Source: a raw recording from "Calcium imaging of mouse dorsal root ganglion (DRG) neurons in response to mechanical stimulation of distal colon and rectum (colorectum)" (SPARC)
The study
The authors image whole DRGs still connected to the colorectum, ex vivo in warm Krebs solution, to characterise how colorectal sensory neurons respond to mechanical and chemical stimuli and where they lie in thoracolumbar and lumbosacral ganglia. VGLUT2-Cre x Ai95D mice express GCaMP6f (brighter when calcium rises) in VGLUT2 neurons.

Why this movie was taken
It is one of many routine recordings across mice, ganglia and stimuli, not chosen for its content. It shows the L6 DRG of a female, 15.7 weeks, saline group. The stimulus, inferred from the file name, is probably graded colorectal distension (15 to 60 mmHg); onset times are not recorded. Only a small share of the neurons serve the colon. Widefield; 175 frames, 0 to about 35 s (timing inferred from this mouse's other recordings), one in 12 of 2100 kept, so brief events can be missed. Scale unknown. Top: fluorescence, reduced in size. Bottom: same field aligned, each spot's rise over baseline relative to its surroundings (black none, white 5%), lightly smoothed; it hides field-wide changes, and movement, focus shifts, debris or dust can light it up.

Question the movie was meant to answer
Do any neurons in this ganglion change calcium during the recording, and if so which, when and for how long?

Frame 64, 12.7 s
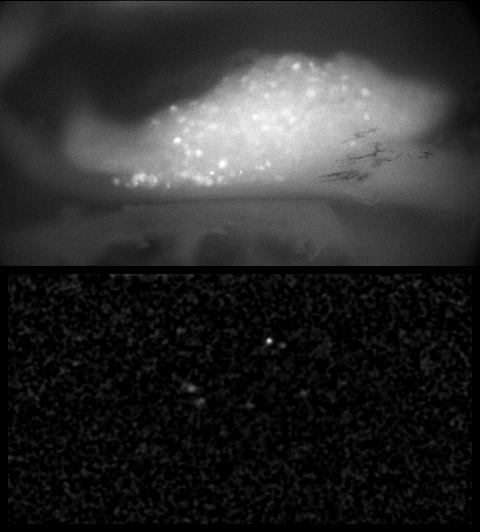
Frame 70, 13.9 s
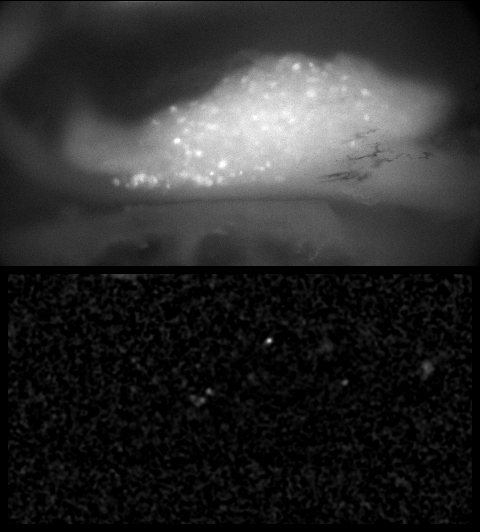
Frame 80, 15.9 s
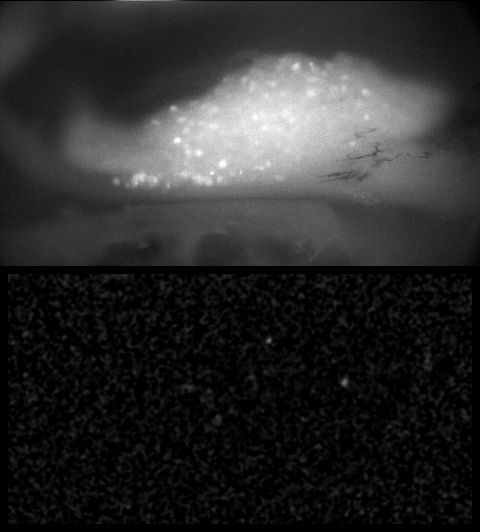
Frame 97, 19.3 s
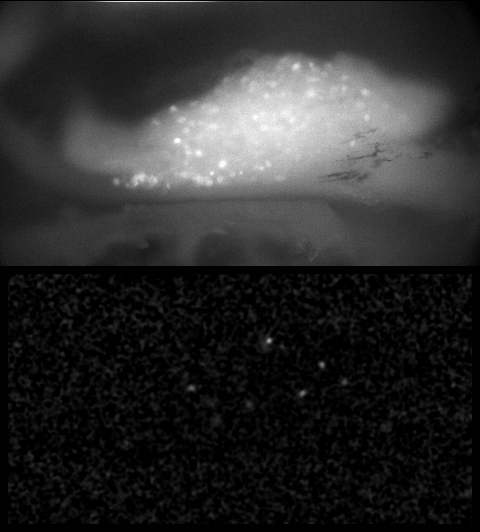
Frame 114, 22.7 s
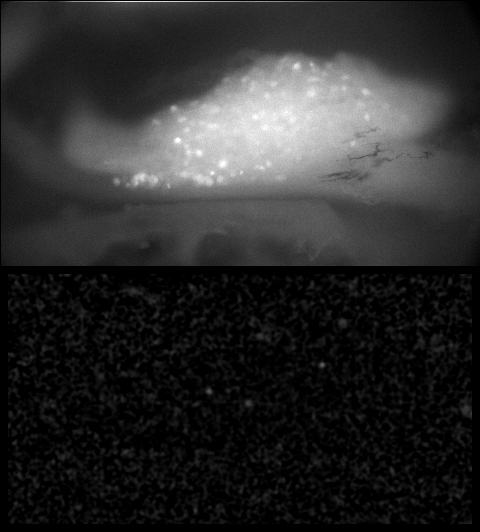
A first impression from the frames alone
A maintained and a brief responder, side by side, rise at the last three displacement onsets. Seen: at about 12, 18.5 and 25 s both compact, soma-sized rises climb within about half a second of the ganglion being displaced. The neighbour fades within about a second each time. The upper-margin cell lasts for seconds and is strongest in the last and largest displacement (25 to 28.8 s). Static bright somata do not follow. Inference: these are a slowly and a rapidly adapting colorectal distension afferent, if the displacements mark the pressure steps. Traction on the ganglion or nerve could also excite them directly.

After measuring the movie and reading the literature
Gut sensory neuron fires briefly at pressure rises
In a mouse ganglion still wired to the gut, one nerve cell gave a roughly one-second calcium blip at each of the last three of four probable gut-pressure steps, and did so again in a second recording, while its longer-firing neighbour responded in the first recording only.

What caused these signals is untested: no pressure was logged, the nerve was not pulled separately, and conduction was not blocked. What can be seen is as follows.

Two neighbouring neurons at the upper margin of this L6 ganglion rise when the tissue is displaced. Four displacement episodes begin near 5.4, 12.0, 18.4 and 24.8 s and last about 5 s, matching the paper's program of 15, 30, 45 and 60 mmHg in 5-s steps. That displacement marks pressure is inference. The first reader's 'last three onsets' are steps two to four.

The brief responder, B, rises about 2-3% at those three onsets and is back at baseline in about a second. Nearby static somata stay flat and the signal decays while displacement is held. In a separate distension recording at nearly the same focus, it does so again: 6 of 6 later onsets in 2 of 2 recordings. My first analysis of that recording had active neighbours in the background; removing them leaves the result intact. Of 2,581 points tested across the ganglion, only B rises at all three onsets in both movies. This is one cell in one mouse.

B is not silent otherwise. In both distension movies it is active before step one and falls quiet within a second or two of its start. It bursts during shear in both shear movies, and not before flow. One spike gives a 1.3 s transient in this system, so 'rapidly adapting' may mean one to a few spikes.

The longer responder, A, is less secure. It rises at 3 of 3 onsets here but at none in the repeat, where only changes under 1% remain. It starts to creep up before step two, outlasts it, fades quickly at step three, bursts again at 21.4 s and decays during the largest hold. In both shear movies it fires before flow. An irregularly active cell fits as well as, or better than, a slowly adapting distension afferent.

Traction remains the main rival for B. Its response does not grow with displacement and there is no response to release, which is evidence against but not proof.

The nearest paper, the source PMC7991386, sorts cells by threshold and shear, not by adaptation, in the text read; its figures could not be viewed. Slow and rapid adaptation are both known among colorectal afferents, with rapid responses described for splanchnic mesenteric fibres. The finding is therefore a new case of a known kind. What may be new is B's early activity giving way to onset-only responses, seen in one cell and two trials. Full-rate traces with a logged valve signal and a longer baseline would test it.

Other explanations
1. Traction on the ganglion, root or nerve excites B directly (about 25%; untested). For: rises coincide with displacement. Against: response does not grow with displacement (3.4, 2.0, 1.9% at 0.8, 0.9, 3-5 px); no off-response when tissue springs back at 29.8 s; B bursts in mid-shear when displacement is steady (lyr2_3).
2. Motion, focus or dust artefact (under 5%). Against: signals decay while displacement holds; static somata flat; compact spots; rises survive local registration; real dust crescents persist instead.
3. Neighbour contamination in lyr1_2, where an active cell C lies 6-9 px from A and B. Tested: B's pattern and A's near-silence both survive. A retains small changes (+0.9, -0.7, +0.9%), none above z 3.5, so a weak response cannot be excluded.
4. A is a true slowly adapting, high-threshold afferent that failed in lyr1_2 (25%). Focus loss alone is unlikely: A is bright in lyr1_3 at a similar focus.
5. B's early activity ended near step 1 by chance (about 30%; 2 of 2 trials is few).

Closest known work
Nearest: PMC7991386 (opened): same preparation, mouse line and protocol; 456 colorectal neurons classed by threshold and shear; no sorting by adaptation or ongoing activity in the text read.
PMC6513768 (opened): 791 lumbosacral neurons by GCaMP6f, same 5-s steps, same four classes, no passage found on adaptation.
PMC6288476 (opened): review. Pelvic muscular afferents adapt more slowly to maintained distension than splanchnic ones; rapidly adapting distension responses are described for mesenteric afferents, said to be specific to the splanchnic innervation. Same: both adaptation styles known. Differs: B is onset-only in L6.
PMC3791392 (opened): maintained discharge in mouse rectal afferent endings under maintained stretch.
PMC5298880 (opened): irregular spontaneous firing with quiescent spells in human rectal nerves; multiunit, no distension steps.
Left as new: only B's early activity giving way to onset-only responses (1 cell, 2 of 2 trials).

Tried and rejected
Duplicate file as the reason for B's repeat (rejected). Dust, motion and focus. Contamination of B's background by active neighbours in lyr1_2 (the first analysis did include them; rerun in checks, conclusion unchanged, but the offset-template rank in lyr1_2 became 2/175 instead of 1/175). Onset z-scores alone: at 18.4 and 25 s they gave 17 and 51 positive and 15 and 58 negative peaks at tissue edges, so the joint three-onset, two-movie test was used. A's offset-template rank was 6/175 here and 36/175 in lyr1_2. Cell C at about 275,74 in lyr1_2 rises at all four steps and holds for seconds, but is silent in the main movie and fires irregularly in lyr1_3, so it is no firmer than A.

Processing: the deposited stack is motion-aligned, which leaves residual shifts up to about 0.4 px; one frame in 12 was kept and the image reduced in size. These could blur onset by about 0.2 s and hide single spikes, but could not make a compact rise that decays during a hold. The bottom panel's smoothing and surround subtraction were bypassed by using the top panel.

